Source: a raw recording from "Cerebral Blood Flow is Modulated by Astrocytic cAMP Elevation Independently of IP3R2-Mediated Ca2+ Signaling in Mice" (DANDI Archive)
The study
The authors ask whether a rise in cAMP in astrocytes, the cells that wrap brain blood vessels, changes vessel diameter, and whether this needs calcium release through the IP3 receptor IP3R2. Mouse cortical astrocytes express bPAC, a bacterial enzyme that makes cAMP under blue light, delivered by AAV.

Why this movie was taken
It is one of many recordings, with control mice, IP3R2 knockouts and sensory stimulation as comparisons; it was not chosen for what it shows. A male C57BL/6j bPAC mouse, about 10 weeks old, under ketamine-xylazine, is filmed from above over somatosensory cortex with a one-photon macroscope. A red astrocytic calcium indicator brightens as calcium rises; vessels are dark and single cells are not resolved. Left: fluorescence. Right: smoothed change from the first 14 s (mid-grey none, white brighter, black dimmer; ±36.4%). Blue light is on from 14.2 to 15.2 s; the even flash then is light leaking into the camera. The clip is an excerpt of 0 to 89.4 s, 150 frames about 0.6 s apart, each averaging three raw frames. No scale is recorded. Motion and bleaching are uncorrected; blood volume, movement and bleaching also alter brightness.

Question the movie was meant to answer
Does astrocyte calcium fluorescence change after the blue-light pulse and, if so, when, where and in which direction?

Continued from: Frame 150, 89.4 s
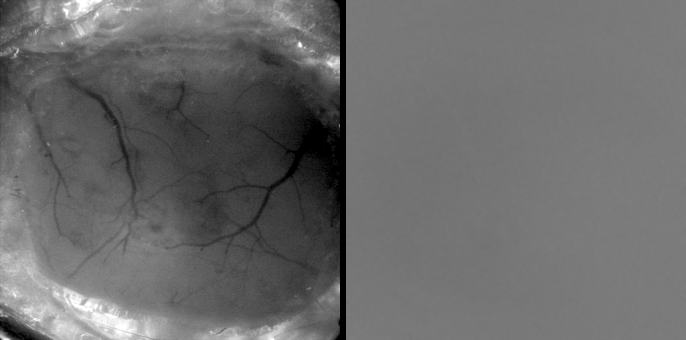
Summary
Astrocytes tile the cortex and wrap its vessels; here bPAC lets blue light make cAMP inside them while an indicator reports calcium summed over many cells. Until 14.2 s they were quiet, with a nearly flat change map. During the pulse, light leak masked most of the signal. At 15.6 s, with the light off, almost the whole exposed cortex was brighter than before. It peaked at 16.8 s, near +40% around the branching end of one pial vessel and about +17% in the far corner, where the peak came one frame later. No travelling front was resolved. The signal halved in about 4 s, fell quickly to about 24 s, then slowly. The less responsive cortex reached baseline by about 63 s and the rest by about 72 s. It ended 1 to 4% below, less than a control mouse lost with no transient, so bleaching suffices.

The likely sequence is that bPAC-made cAMP promoted release from stores, then release waned and pumps restored rest. The movie shows neither cAMP nor the release channel. The main pial trunks that could be measured kept their width within about 3%; thin vessels are less certain, and the largest vessel's dark trunk could not be measured.

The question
Yes: astrocyte calcium fluorescence increased after the pulse. The rise had probably begun by the 15.0 s frame, was clear at 15.6 s, peaked at 16.8 to 17.4 s and faded over tens of seconds. It covered nearly all exposed cortex, strongest around one vessel's branching end and weakest in the far corner. No convincing calcium decrease followed.

The movie answers clearly when, where and in which direction fluorescence changed after the light, but only partly whether all of it is local calcium. Growth after light-off excludes leak. Two more recordings from this mouse and one from another bPAC mouse show the same kind of rise, peaking at about 17 to 19 s, while one control mouse shows the flash and no rise, which argues against a direct light effect if its indicator is comparable. Bone and tissue around the cortex also brightened, by up to 18%, probably with scattered fluorescence, so values near the edge are uncertain. None of this tests a need for IP3R2.

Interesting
1. The signal fell from about 16.8 s, when cAMP was probably still raised: in other work, cAMP-gated currents evoked through bPAC take about 10 s to halve (PMC8522238). Release may adapt, or stores partly empty. I am confident of the decline, but not of its relation to cAMP. Imaging a spectrally compatible cAMP sensor with calcium, and giving paired pulses at varied intervals, would test recovery from adaptation or depletion.

2. Regions differed more than twofold in amplitude yet followed nearly the same time course, with the edge peaking less than 0.6 s after the centre. Uneven bPAC, indicator expression or light is the simplest explanation; real differences between astrocytes are possible. The pattern is clear, its cause unknown. Mapping expression histologically and moving a small light spot would separate these; a spot would also show whether the response spreads through gap junctions.

3. A small patch beside the vessel's branches responded less, and its contrast shrank with the transient until it was barely detectable at 73 s. It probably holds weakly expressing or damaged astrocytes, or lies under blood. I am confident of the weaker response, unsure of its cause. Haemoglobin reflectance imaging and two-photon imaging of the patch would help.

